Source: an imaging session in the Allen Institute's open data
# Serotonin axons in motor cortex are active while a mouse seeks water and fall quiet when it gets it

A thirsty mouse licks at a spout that is sliding towards it but is still dry. In its motor cortex, the axons of serotonin neurons brighten together and stay bright for as long as it keeps trying. Then a drop arrives. Within a fifth of a second the axons begin to dim, although the licks still come as fast as before.

In the session described here this happened trial after trial for about eleven minutes. Then the mouse mostly stopped licking in advance, though it went on drinking. The serotonin surges stopped too, while the cortical neurons among those axons kept answering each drink. The two parts of the circuit lie micrometres apart and behave differently: the axons follow the pursuit of water, or the vigorous movement that goes with it, and the strongest cortical responses follow its consumption.

## The system and the experiment

Cortex receives its serotonin from the raphe nuclei of the brainstem, whose neurons send thin, widely branching axons through the forebrain. Other work links these neurons to reward and patience. In the dorsal raphe, most fire steadily while a mouse waits for sucrose and then burst when it arrives (Li and colleagues, 2016, Nature Communications). Recordings at the source leave open which part of that message reaches a particular cortical area.

This eight-month-old male mouse carried two calcium indicators. A green one, jGCaMP8s, was targeted to axons. It came from a virus injected at dorsal raphe coordinates and was genetically restricted to neurons that make the serotonin transporter. A red one, jRGECO1a, labelled cortical neurons, presumably mostly pyramidal cells. Two-photon imaging followed both in a half-millimetre square of primary motor cortex, 172 µm deep, in upper layer 2/3. It captured 147 active neurons and a sparse web of serotonin axons.

The task was a brain-computer interface. After a tone, the fluorescence of one chosen cortical neuron drove a spout towards the mouse. If the spout arrived within ten seconds, the next lick released water. The mouse was rewarded on 93 of 95 completed trials in 19 minutes. Only licks that touched the spout were recorded.

Activity is given as percent fluorescence above a running baseline. The axon signal is pooled across the field unless stated otherwise, and it idles at 6 to 8% on this scale. Its size is approximate, because the axons' light had to be separated from that of the surrounding tissue. It measures calcium in the axons, which is a step short of serotonin release. All measurements come from this one session.

## 1. The axons rise together during anticipatory licking

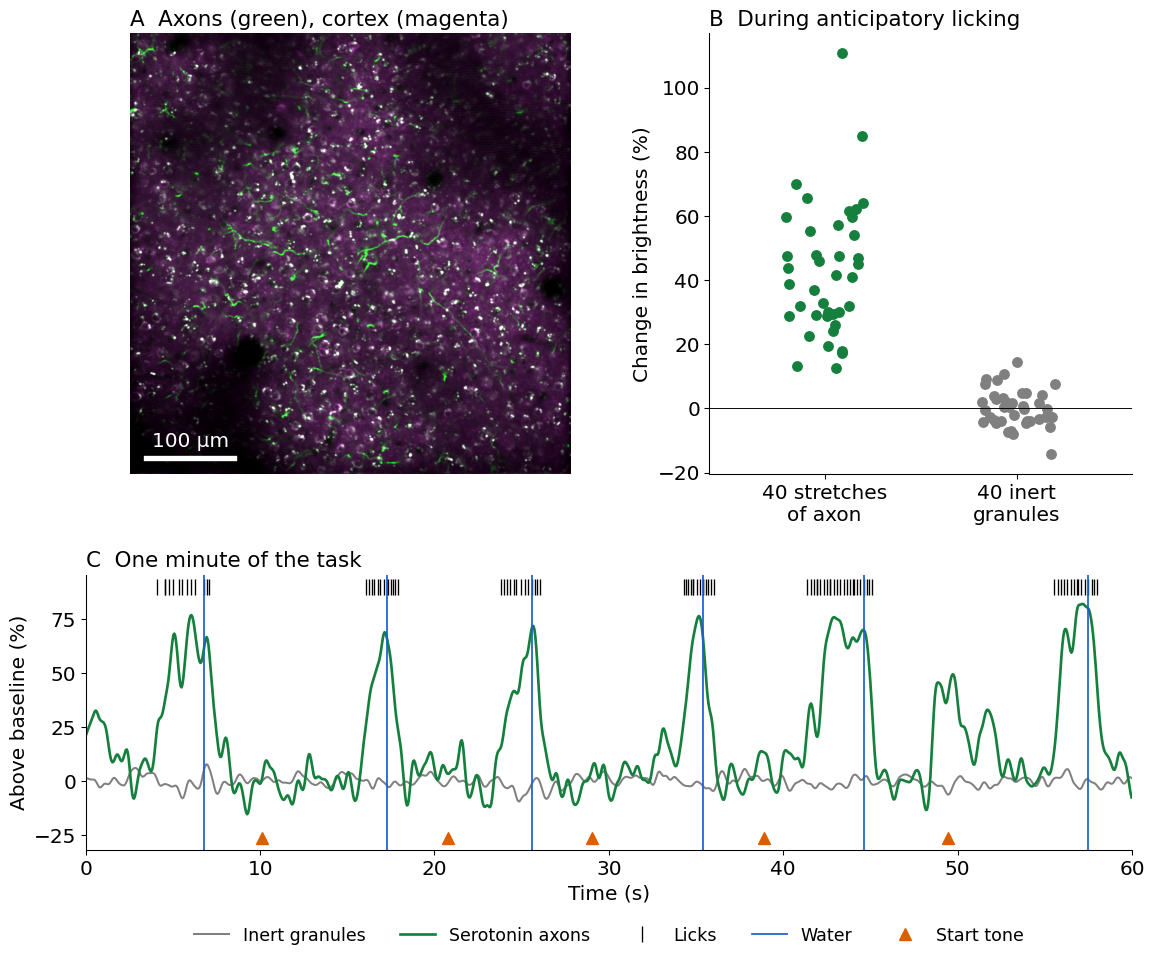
The mouse usually began licking before the spout had finished its journey, when licks could not yet yield water. The axons brightened in every one of 44 well-separated bouts of this anticipatory licking, on average from 8% to 59% above baseline. The rise began about 0.2 s before the tongue first touched the spout and was largely complete within a second. It showed no adaptation over that short span: in 19 long bouts the signal stood at 54% after 0.7 s and 68% after 1.6 s. The start tone added nothing measurable. Up to about one surge in ten, usually a smaller one, came without a recorded lick, as at 50 s in panel C.

The message was much the same everywhere. All 40 of the best-measured stretches of axon brightened, most of them significantly, by 13% to 111% with a median of 41% (panel B). None did the opposite. The two halves of the field rose and fell together, with a correlation of 0.81. Either a few raphe neurons supply all these branches, or many neurons share one drive. The images cannot tell which.

Thin axons are vulnerable to movement artefacts, and licking did shift the brain by about 1.4 µm. The slow course of the axon signal closely followed that shift (correlation 0.83). But the tissue also holds small, constantly fluorescent granules, white in panel A, which move with it. Forty of these changed by between −14% and +14%, with a median of zero. A change of focus should brighten some structures and dim others, as it did the granules. Nor did the axons brighten with the rapid jolts inside a bout. Their signal is very probably real calcium entry.

## 2. After water, the signal starts to fall before the licking stops

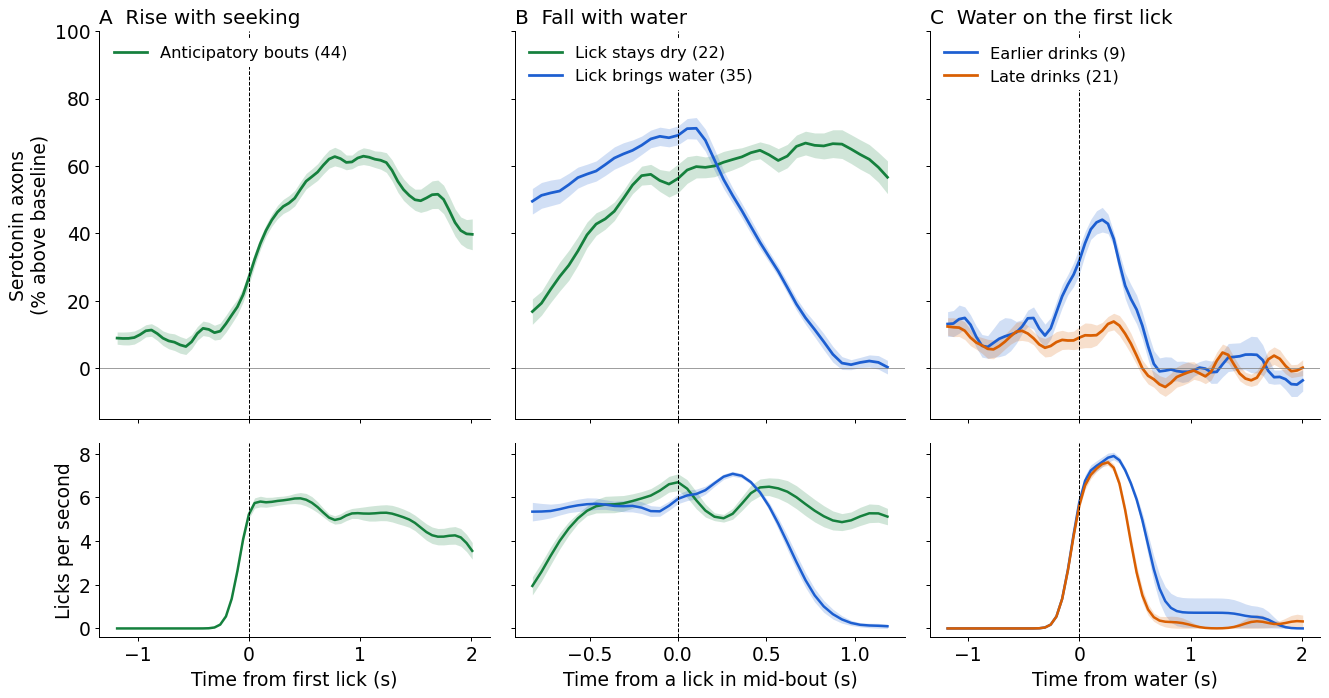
The clearest comparison is between licks in the middle of a bout that did or did not bring water (panel B; shading shows standard errors). After 22 licks that stayed dry, the axons held their level, going from 57% to 63% over the next half second. After 35 licks that brought water, they fell from 71% to 33%. The tongue kept the same pace over that interval, at 5.7 and 5.9 licks per second.

The fall began 0.15 to 0.2 s after the valve opened. Licking stopped at about 0.6 s, and the fall was complete by about 0.9 s. By the last lick of a rewarded bout the signal was down to 19%. At the last lick of a bout that ended without water it was still 47%. From one to two and a half seconds after a drink, the axons sat about ten percentage points below their level early in the trial. That undershoot suggests they have some ongoing activity that can be paused.

Water produced no clear extra burst. The small rise just after a wet lick was not reliably different from that after a dry one. When water came on the very first lick of a bout, the axons reached 42%, much like the 40% at the start of an anticipatory bout, and then fell. These axons therefore differed in two ways from the dorsal raphe neurons described by Li and colleagues. They lacked the reward burst, and waiting without licking did not excite them. The projection to motor cortex may be specialised, although the tasks and rewards also differ.

Because calcium signals lag spikes, the parent neurons probably cut their firing almost as soon as water is delivered. One guess is that a drive tied to seeking is withdrawn at that moment. Another is that the sensation of water recruits inhibition in the raphe.

## 3. The signal follows the attempt and keeps no fixed time

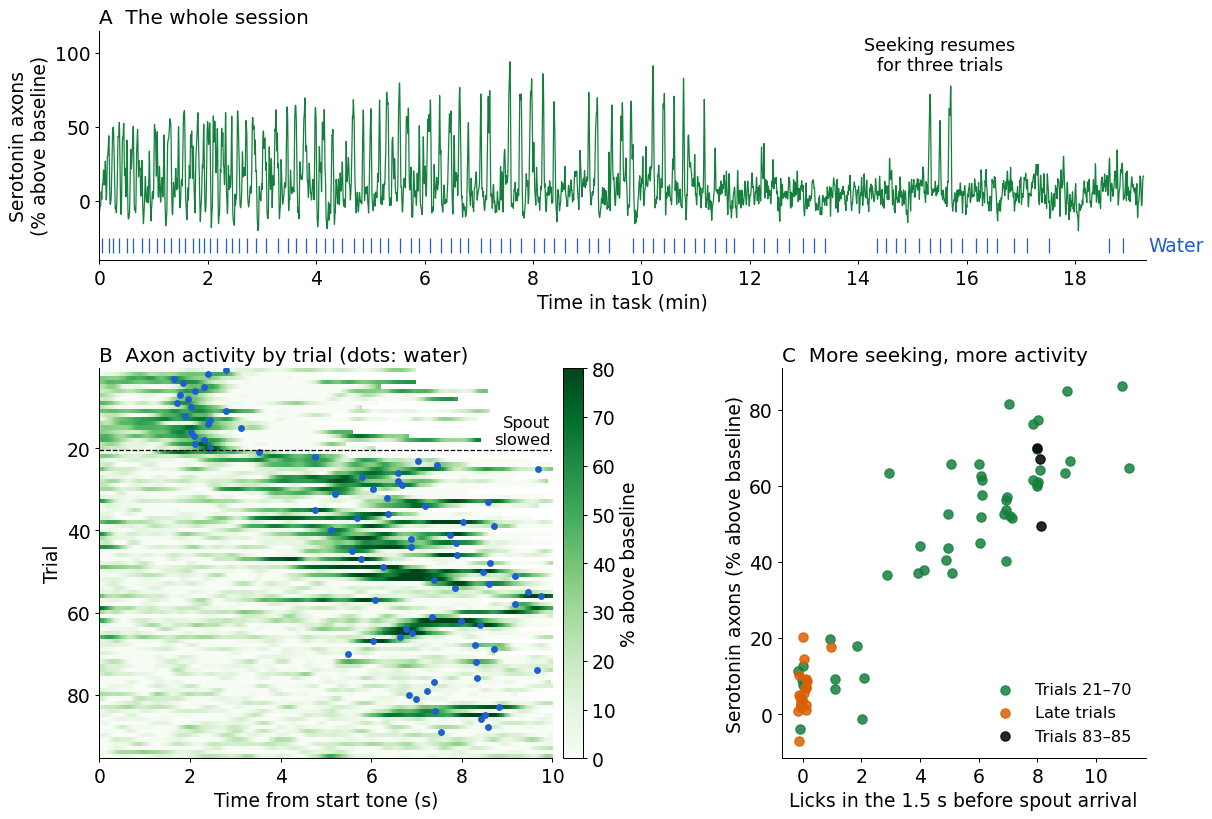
After 20 trials the interface was made less sensitive, and the spout's median travel time grew from 2.0 to 7.0 s. The axons moved with it (panel B). Two seconds after the tone they had averaged 46% above baseline. By the third slowed trial they were at 9%, and they averaged 7% at that moment up to trial 70. Their rise now came about 5 s after the tone and 1.6 s before the spout arrived, and it came later on slower trials. No lasting response marked the time at which water used to come.

The spout's approach was not sufficient, however. On five trials in the middle of the session the spout arrived without any anticipatory lick, and the axons stayed at 6%, against 50% on the other trials of that period. Across 73 slowed trials, their level just before arrival tracked the number of licks with a correlation of 0.94 (panel C). The correlation was still 0.91 once the slow trend across the session was set aside.

One plausible chain is that the mouse senses the spout coming and decides to try for it, and the raphe is recruited along with that decision. Stimulating serotonin neurons makes mice try longer at a failing reward site (Lottem and colleagues, 2018, Nature Communications), which would suit such a signal. The same kind of stimulation did not prolong repeated lever pressing, however (Taira and colleagues, 2024, Frontiers in Neuroscience).

## 4. When the mouse stops seeking, it drinks without a serotonin surge

Through trial 70, the mouse licked in advance on 64 of 69 rewarded trials and collected its water a median of 0.12 s after the spout arrived. Afterwards it licked in advance on only 5 of 24. Leaving aside one brief revival, there were 21 late drinks. The mouse left these waiting for a median of 3.3 s, and once for 48 s. It was probably becoming sated, though fatigue or drowsiness could look the same.

Axon activity before the spout's arrival fell from 42% to 6%. The late drinks themselves also failed to excite the axons. Each involved about four quick licks, yet the signal went only from 9% to 11%. Nine similarly isolated drinks earlier in the session had raised it to 42% (second figure, panel C). The dip after water survived, still about ten points deep, so the rise and the dip seem to have separate causes.

The axons' resting fluorescence faded by about a fifth over the session, but they could still respond. Their response per bout did not shrink while the mouse was engaged. And on trials 83 to 85, after nearly four minutes of little seeking, the mouse abruptly licked in advance again. The axons returned at full strength, 62% above baseline, and went quiet again when the behaviour stopped. What changed over the session was how often the pathway was recruited.

One rival reading remains open. Late drinks displaced the brain by only 0.4 µm, against 1.0 µm for the earlier isolated drinks and 1.5 µm for anticipatory licks, so they were probably gentler movements. Displacement also eased as the axons dimmed after water in mid-bout, from 1.3 to 0.8 µm in half a second. The axons clearly do not count licks, but they could be reporting the effort of reaching with the tongue, or the body movement and arousal that accompany it. Effort and eager expectation rose and fell together here and cannot be separated.

## 5. The neuron controlling the spout fired after the reward

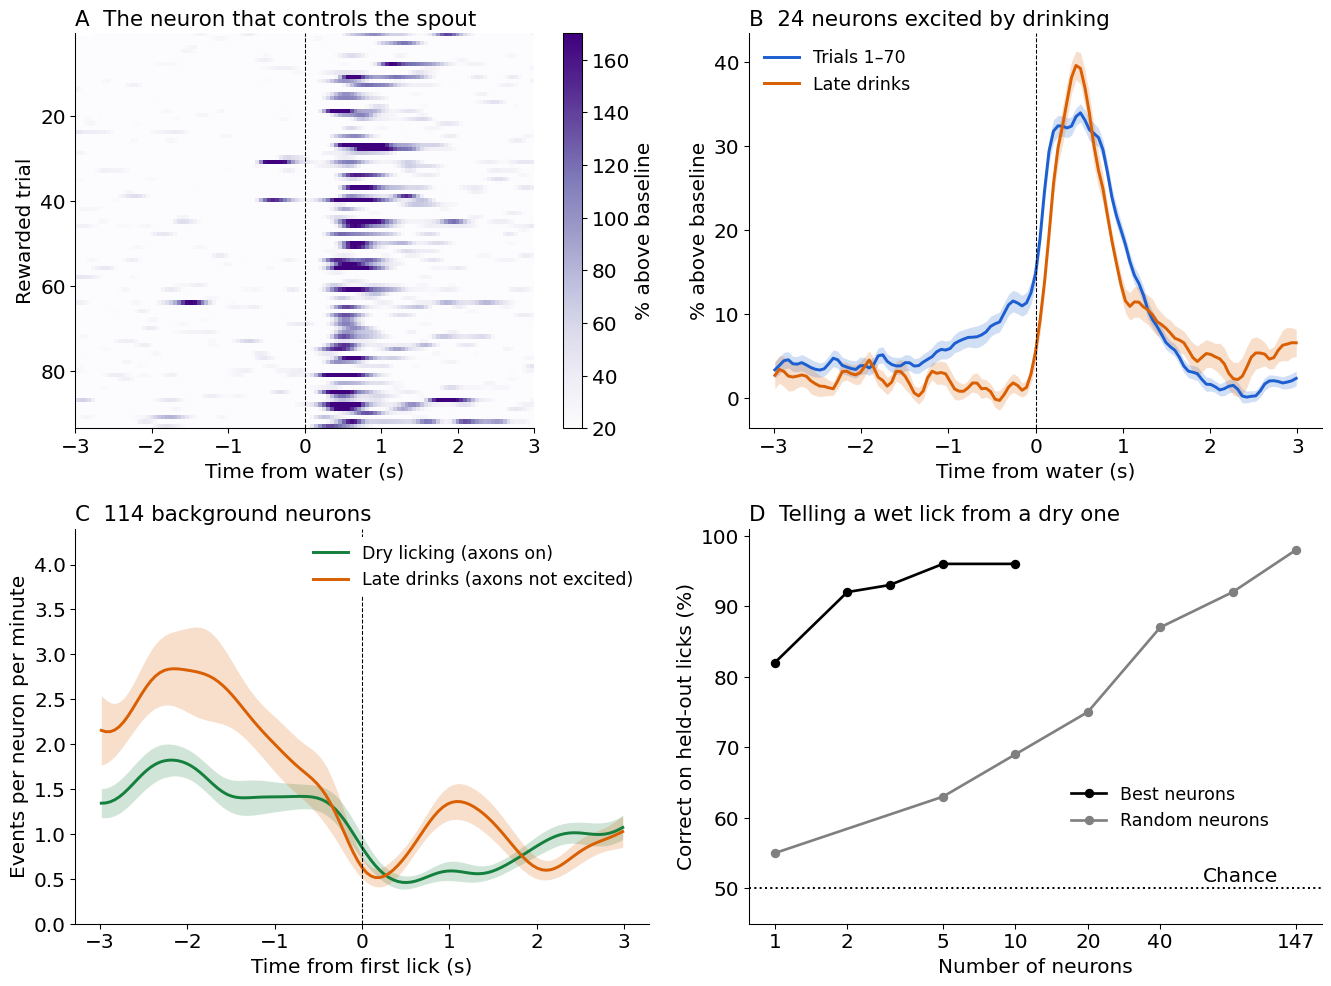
A success rate of 98% suggests that the mouse had mastered the interface. The controlling neuron shows otherwise (panel A). Of its 71 clear calcium events, 50 came in the 1.5 s after water, typically peaking at 0.6 s. Only 13 came during the spout's approach, although approaches filled half the session. Its event rate was about 16 times higher after the reward than while it could earn one.

This neuron was tied to drinking itself. On 12 late trials when the mouse left the water waiting for over two seconds, it averaged 6% above baseline after the spout arrived and 62% after the drink. It stayed at baseline when dry bouts of licking began or ended.

The spout moved anyway, because the neuron's resting fluorescence, including measurement noise, exceeded the threshold for movement 61% of the time. On 81 of 93 rewarded trials the spout completed its journey without one clear event; a looser definition of an event still leaves 69. Events did help when they occurred, shortening the slowed journey from 7.3 to 6.2 s. But the neuron's activity during the approach did not grow with practice, and the journey did not get faster.

In other mice on this task, the controlling neuron on average roughly doubles its activity within 40 trials (Daie and colleagues, 2026, bioRxiv preprint). One possible reason it did not here is that water came almost regardless, leaving little to reinforce. The serotonin signal in this session is thus best understood as belonging to a mouse pursuing a nearly certain reward. It says little about serotonin during successful learning.

## 6. A small cortical group reports drinking, eager or not

In the second after water, 26 of the 147 neurons (18%) were excited and 34 (23%) were suppressed, where chance would give one or two in all. Excitation was the stronger effect, with a median of 17 percentage points against 5 for suppression. The excited cells peaked at different times, from 0.05 to 0.8 s, spanning the drink. Dry licking excited 19 neurons, 12 of which also belonged to the drinking group. When water arrived in mid-bout, 16 neurons increased their activity and only five dropped, as the axons did.

As a group, these neurons were little affected by the loss of eagerness (panel B). The 24 that responded during the first 70 trials averaged 28% above baseline then and 26% during the late drinks. The average hides a split: about a third lost more than half their response, while the others largely kept or increased theirs. Most of the cortical response to drinking evidently needs no serotonin surge. It probably arises from sensory and motor inputs concerning the mouth.

Very few cells are needed to tell whether a lick brought water (panel D). On held-out licks, the best single neuron was right 82% of the time, the best two 92% and the best five 96%. Shuffled labels rarely exceeded 65%. Randomly chosen neurons needed a group of about 80 to match the best two, so the information is concentrated in a few cells. It could reflect the water itself or a change in tongue movement.

The excited cell bodies were unevenly placed. They made up 21 of the 47 neurons near the rim of the field, but only 5 of the 100 nearer its centre, although small, dendrite-like profiles answered the drink there too. This is unexplained. A curved imaging plane that samples a different depth at its edges is one possibility.

## 7. Background activity pauses with or without the serotonin surge

The other 114 neurons, excited by neither kind of licking, fired sparsely in the background. When dry licking began and the axons brightened, their calcium events dropped from 1.6 to 0.5 per neuron per minute (panel C). Serotonin is an obvious suspect, because stimulating the raphe suppresses spontaneous activity in visual cortex (Azimi and colleagues, 2020, eLife).

The pause did not need a surge, however. During late drinks the same neurons fell by about the same two thirds, from 2.4 to 0.8 events per minute, in a decline that began before the first lick. Among dry bouts, larger surges did go with slightly deeper dips in these neurons' fluorescence (correlation about −0.3), but the link was no longer reliable once the number of licks was allowed for. The pause more probably comes from local inhibition or another input that accompanies movement, although serotonin may add to it.

The background also changed slowly. In periods without licking, these neurons' event rate rose from 1.5 to 2.0 per minute after the mouse disengaged, a rise confined to spells more than five seconds after the last lick. Shared fluctuations in the surrounding mesh of cortical dendrites and axons grew from 2.5% early in the session to 4.7% late, while those of the inert granules were unchanged. This resembles the more synchronised cortex of disengaged mice (Jacobs and colleagues, 2020, Current Biology).

The fluctuations had already reached 4.0% between minutes 7 and 12. Single serotonin surges were still at full size then, but they filled only 15% of the time, against 28% earlier, and licking had nearly halved. Cortical state, serotonin activity and behaviour thus drifted together, and this session cannot say which led.

## What the circuit appears to do

In this mouse, serotonin axons gave a patch of upper motor cortex one shared signal lasting seconds, present during an eager, vigorous attempt to get water and cut short by success. A small set of cortical neurons then reported the drink. The sparse background firing of the rest fell by more than half when licking began, whether or not the axons surged.

What the serotonin does in this tissue remains a guess. Its timing would let it sustain an action that has not yet paid off, or mark the synapses active during the attempt for later change. Delivering water unexpectedly, and varying how far the tongue must reach, would show whether the axons follow the expectation or the effort.

